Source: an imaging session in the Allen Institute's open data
# Deep visual cortex in a mouse that sits still: responses swing threefold while false alarms stay level

The best-known way to enlarge responses in mouse visual cortex is to let the mouse run. This mouse did not run. It sat for an hour watching flashed photographs and licking for water, and its wheel exceeded 1 cm/s for only 0.1% of that time. Yet deep excitatory cells of its primary visual cortex answered the same picture nearly three times more strongly at some moments than at others.

The swings followed the animal's state and actions. Responses were large when the pupil was wide. After a lick or two, even unrewarded, the next response was two thirds larger. A reward was followed by more than ten seconds of enlarged responses. Through all this, most cells kept their preferred pictures, and the mouse was no more likely to report a false change with a wide pupil than with a narrow one.

## The circuit and the experiment

The 141 cells lay in one plane, 375 µm below the surface of primary visual cortex, in a six-month-old female. That depth is probably the top of layer 5, whose pyramidal cells combine input from the layers above with feedback from other areas and send the result to other cortex and to subcortical targets. The cells carried the calcium indicator GCaMP6f. Their activity is given as the percentage change in fluorescence, ΔF/F, which grows with firing but is not proportional to it.

One of eight photographs flashed for 0.25 s every 0.75 s, with grey between flashes. It repeated until it was replaced by another, and a lick just after the change earned water. About 3% of flashes were omitted. Five minutes of plain grey came before and after the task. The mouse had learned the task with other pictures and had seen this set in five earlier sessions.

It was an impatient performer. It caught 109 of 166 changes, typically touching the spout after 0.36 s, but cut short 653 of 843 trials by licking early. It largely gave up in the last seven minutes, so comparisons of its choices below cover the first 53. Its many unrewarded licks make it possible to see the effect of acting apart from the effect of reward.

All measurements come from this one session. The cells' signals exclude a shared glow from the neuropil, the mesh of axons and dendrites around them, which also held stray screen light and a probably instrumental flicker. Ranges in brackets are 95% confidence intervals.

## Each picture has a small, lasting set of cells

Sixty-eight cells (48%) responded reliably, by at least 2% ΔF/F, to one or more pictures, and about half as many reached 5%. Of these picture-driven cells, 44 responded to only one. Each picture recruited 10 to 19 cells, and the ten strongest cells supplied 48% of the summed response. Strong cells reached half their peak about 0.11 s after the picture appeared. Driven cells were nearly twice as common in one half of the field as in the other, but those sharing a preferred picture lay no closer together than other pairs.

This small population identified the picture on 90% of single held-out flashes, where chance is about one in eight. The strongest picture produced 30% of all the evoked activity, but the mouse found it no easier, catching 57% of changes to it against 66% overall.

Preferences held. Between the first and last twenty minutes, 58 of the 68 cells kept the same best picture, as did 33 of the 35 strongest. Randomly chosen runs of flashes from the same hour agreed about as well, so preferences showed no clear drift. Response size was less stable: 8 cells more than doubled and 11 more than halved. Some of this may be optical, because the tissue slid 27 µm sideways during the task, and changes in response weakly followed changes in a cell's resting brightness.

The likely basis of the stable preferences is fixed wiring. Each cell would receive strong input only from those pictures that put the right features in its receptive field.

## A wide pupil goes with nearly tripled responses

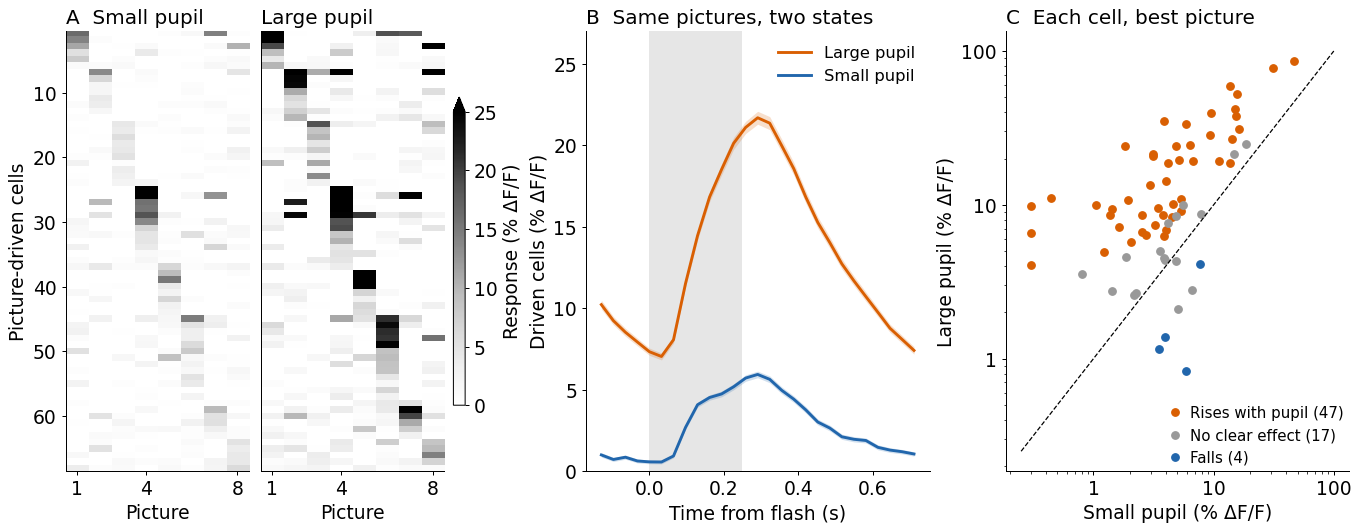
*Figure 1. Responses to repeated pictures when the pupil was in its smallest and largest fifth. A: the 68 picture-driven cells, in the same order in both maps. B: the cells driven by the picture on screen. The flash is shaded, and the raised starting level includes calcium left from the previous flash. C: one point per cell, with the weakest responses placed at the left edge.*

From the smallest to the largest fifth of pupil sizes, the response to a repeated picture grew 2.8-fold (2.5 to 3.2), from about 5% to about 14% ΔF/F, allowing for leftover calcium. Responses rose significantly with the pupil in 47 of the 68 cells and fell in 4.

The extra activity was selective. Pictures that did not drive a cell still evoked, on average, less than 0.2% ΔF/F with a wide pupil, and 50 cells had the same best picture in both states. The population therefore became more informative, identifying 97% of flashes with a wide pupil and 83% with a narrow one.

The effect appeared in each third of the hour. It was 3.2-fold with no licking near the flash, 2.7-fold long after any reward, 2.5-fold with the brain near its resting position and 2.4-fold with gaze held to a narrow range. Gaze may thus contribute a little. One rival remains open: the wide pupil was 39% larger in diameter and admitted nearly twice the light. The indicator may also exaggerate the underlying change in firing.

Other work suggests a mechanism. Pupil size tracks the activity of noradrenergic and cholinergic axons in cortex (Reimer and colleagues, 2016, Nature Communications). Stimulating cholinergic axons in visual cortex does not drive cells by itself, but it enlarges layer 5 responses while leaving those of layer 2/3 unchanged (Yogesh and Keller, 2024, eLife). The cells here behaved as that amplifier would predict. However, that study tied acetylcholine mainly to locomotion, which was absent here, and no transmitter was measured in this mouse.

## After a lick, responses grow ahead of the pupil

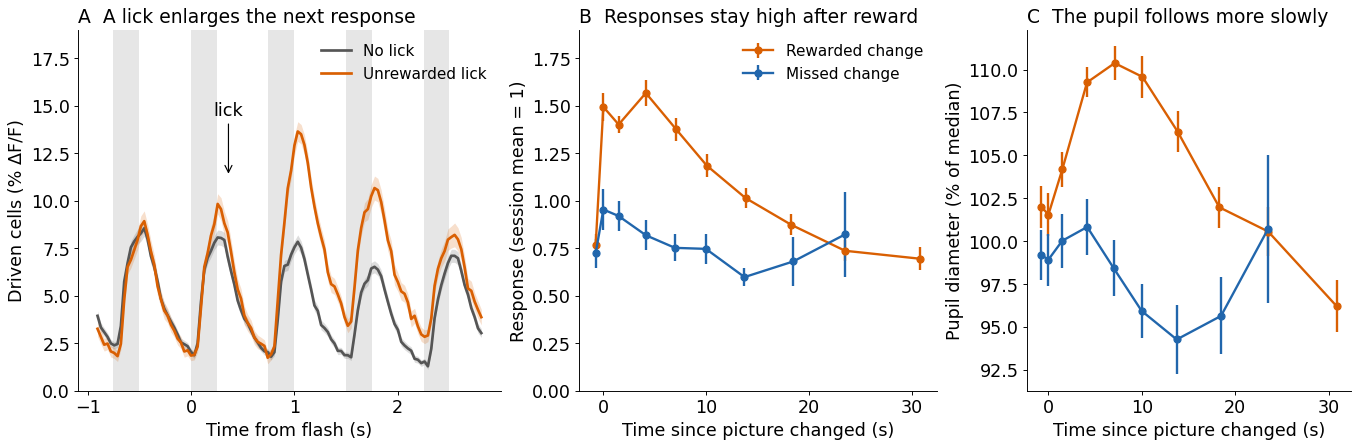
*Figure 2. A: picture-driven cells around an unrewarded lick, with the same picture at every shaded flash. B and C: response size and pupil diameter after caught and missed changes. The first point is the flash before the change. Bands and bars are standard errors.*

On 198 occasions the mouse broke a pause to lick at an unchanged picture, typically twice, and received nothing. The next flash arrived about 0.4 s after the first lick. It evoked a response 1.66 times (1.47 to 1.88) that to the flash before the lick. In comparable sequences without a lick, the ratio was 0.95.

The boost appeared in 55 of the 68 cells and for all eight pictures. It was brief. One flash later, allowing for leftover calcium, the ratio was back to 1.09.

Extra light cannot explain this boost. The pupil was within 1% of its earlier diameter when the flash appeared and only about 3% wider during the response. It had widened by 4% at the following flash, when the boost was nearly over. Licks did come with shifts of gaze, which could move the picture onto less adapted retina. But the boost was still 1.55 when gaze shifted little, and large gaze shifts without a lick gave a ratio of 1.00. It was also intact, at 1.58, when the brain moved least.

Thirty-three bouts of licking at the blank screen before the task produced no clear rise in these cells, though they are too few to rule one out. Something accompanying the lick probably makes the cells more sensitive to their own visual input for about a second.

Feedback from motor areas, a burst of acetylcholine or a brief release from inhibition could each do this, and the recording cannot choose among them. Not every movement has this effect. Spontaneous fidgets in passively viewing mice alter activity in visual cortex without modulating visual responses (Ramadan and colleagues, 2022, eNeuro). One guess is that the lick differs because the mouse is awaiting its outcome.

## Responses stay enlarged long after a reward

Cortical cells usually respond most to a new picture and less to its repeats. Here a changed picture evoked 1.7 times the response to the preceding flash, and responses then sank over some twenty seconds.

How long they stayed high depended on whether the mouse caught the change (Figure 2B). Taking the average repeat as 1, a caught change lifted the response from 0.77 to 1.49. Repeats 3 to 8 s later still averaged 1.47, and only after about 20 s had they returned to 0.73. A missed change lifted the response from 0.72 to just 0.94, and repeats 3 to 8 s later averaged 0.79.

After the same number of repeats, then, the cells responded 1.9 times (1.6 to 2.2) more strongly if the mouse had been rewarded. The ratio was 1.7 without the final idle minutes. Drinking typically ended 3.4 s after the change, and the enlargement outlasted it. The pupil widened by 10%, peaking after 5 to 7 s, and subsided over about the same period as the responses.

Adaptation probably contributes too. Responses also sank after misses, to about 0.6 by 14 s, proportionally as far as after catches, though only 14 misses were followed by so long a run. Pupil size and recent licking accounted for only about 45% of the slow decline. A measure that emphasises abrupt bursts also made the first flash stand out more, with the later repeats at 57% of it, although it showed the same twofold difference between caught and missed changes. Reward, drinking and having noticed the change cannot be separated here.

Reward is known to activate VIP interneurons, which inhibit other inhibitory cells, across much of cortex (Szadai and colleagues, 2022, eLife). A plausible account is that such disinhibition, together with slower arousal, offsets adaptation for several seconds and then fades.

## Arousal adds no false licks, and changes still stand out

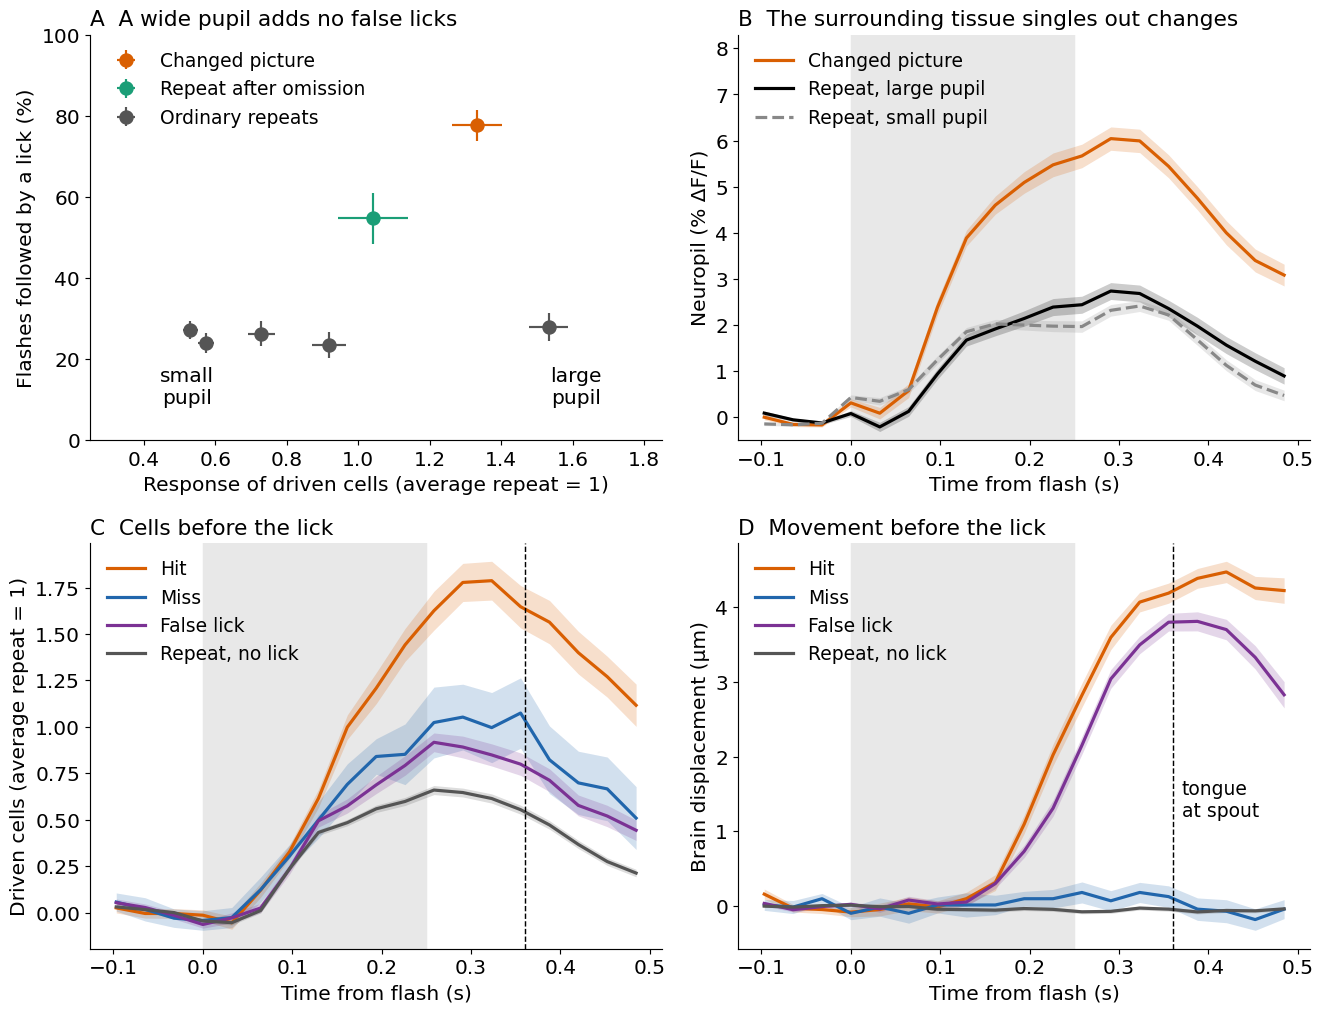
*Figure 3. Flashes that followed a pause in licking. A: licking against response size, with ordinary repeats divided into five pupil sizes. B: the neuropil's response. C and D: the cells' response and the brain's movement before licks at the usual delay (dashed line). A hit is a caught change, and a false lick is a lick at a repeat. Bands and bars are standard errors.*

One account of this task holds that adaptation serves as the memory: a new picture evokes a larger response, which prompts the lick (Hu and colleagues, 2021, PLoS Computational Biology). If the mouse applied a fixed threshold to cells like these, arousal should cause a flood of false alarms.

It did not. Among flashes that followed a pause in licking, repeats evoked about three times the response with a wide pupil as with a narrow one. The mouse licked at 27% of the former and 26% of the latter. Real changes evoked a response in the same range as the aroused repeats, yet drew licks about three times in four.

Changes did stand out in other ways. Counted as abrupt bursts, the driven cells' response to a change was about 1.5 times that to an aroused repeat. The neuropil's response was 2.3 times (2.0 to 2.7) as large, and unlike the cells' it hardly grew with the pupil, by a factor of 1.1 (0.9 to 1.3). Its change signal appeared about 0.1 s after the flash, even on misses, so movement does not explain it.

Omissions also favour the adaptation account. The mouse licked at only 10% of omitted flashes but at 54% of the flashes that followed them, as that model predicts, and the cells' response to those flashes was 29% larger than usual. Caught changes also evoked a larger early response than missed ones, by a factor of 1.32. That estimate is uncertain (1.01 to 1.83), resting on 28 misses.

False licks had little warning in these cells. Movement began well before the tongue arrived: the brain was already shifting by 0.19 s after the flash. Before then, at 0.10 to 0.16 s, the response preceding a false lick was barely different from that to an ignored repeat, with a ratio of 1.09 (0.95 to 1.24). Activity before the flash gave no dependable warning either.

By 0.3 s the population did predict the lick, scoring 0.7 to 0.8 on a scale where 0.5 is chance and 1 is perfect. But brain movement alone scored 0.86. The late signal could simply reflect an action already under way.

Downstream circuits could tell changes from repeats in several ways. The change in the pattern of active cells from one flash to the next scored 0.87, against 0.63 for their summed fluorescence. But their summed bursts scored 0.80 and the neuropil 0.86, so a simple threshold on pooled activity remains possible. One guess is that the decision draws on cells outside this patch that arousal amplifies less.

## A few cells are active between the pictures

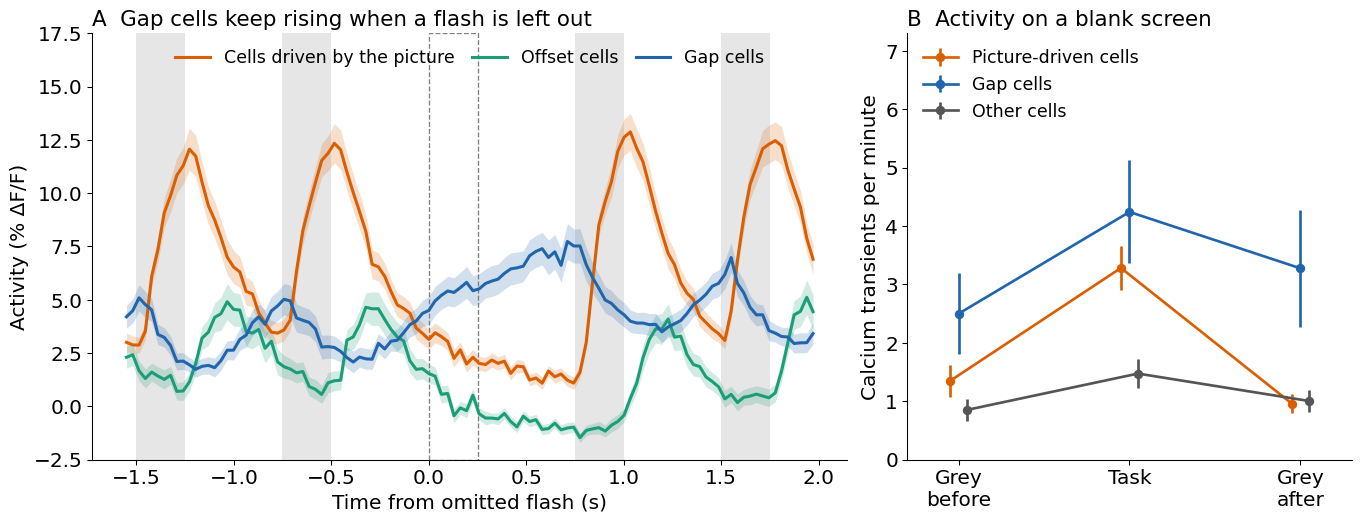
*Figure 4. A: three groups of cells around an omitted flash (dashed outline). B: rates of large calcium transients during the task and on the grey screen before and after it. Bands and bars are standard errors.*

Two small groups, each led by a few strong cells, filled the rest of the flash cycle. Eight offset cells peaked about 0.23 s after the picture disappeared and fell quiet when a flash was omitted. Eleven gap cells, only one of them picture-driven, were suppressed by each flash and climbed during the grey interval until the next flash cut them off.

When that flash failed to come, the gap cells kept climbing, from 4.2% to 7.3% ΔF/F, with 9 of the 11 rising. There was no population-wide surprise response. Only 4 of the 141 cells showed an individually significant rise during omissions.

VIP interneurons in upper layers show similar ramps with familiar pictures (Garrett and colleagues, 2020, eLife), and such ramps can look like expectation. A simpler explanation fits these excitatory cells. They were also unusually active during minutes of blank screen, when no flash was due, producing 2.9 transients per minute against 1.0 in other cells. They probably fire whenever picture-evoked inhibition wears off.

Gap cells were two to three times more active with a wide pupil and about three times more active just after a lick. State therefore affects more than responses to pictures. It seems to amplify whichever cells are free to fire at that point in the cycle.

## The blank screen holds little trace of the pictures

On the grey screen the median cell produced only 0.6 large transients per minute. Picture-driven cells averaged 1.2 per minute there and 3.3 during the task. The strength of a cell's picture response said nothing about its activity on grey (rank correlation 0.02).

Among picture-driven cells more than 30 µm apart, pairs that were coactive on grey tended weakly to vary together across repeats of a picture (correlation 0.1 to 0.3 across pairs, depending on the measure). Coactivity on grey was only faintly related to having similar picture preferences (0.08). Both relations exceeded chance, and in abrupt bursts they were about equally weak. Both are probably underestimates, because activity was so sparse that the two grey periods agreed with each other at only 0.22.

The cells thus showed little sign of reassembling their picture groups at rest. What couples them is unknown, since allowing for pupil, licking and brain movement barely weakened the link. Across the session, the simplest guess is that they receive two kinds of input. Visual input selects which few cells respond, while inputs related to arousal and action set how strongly those cells fire.

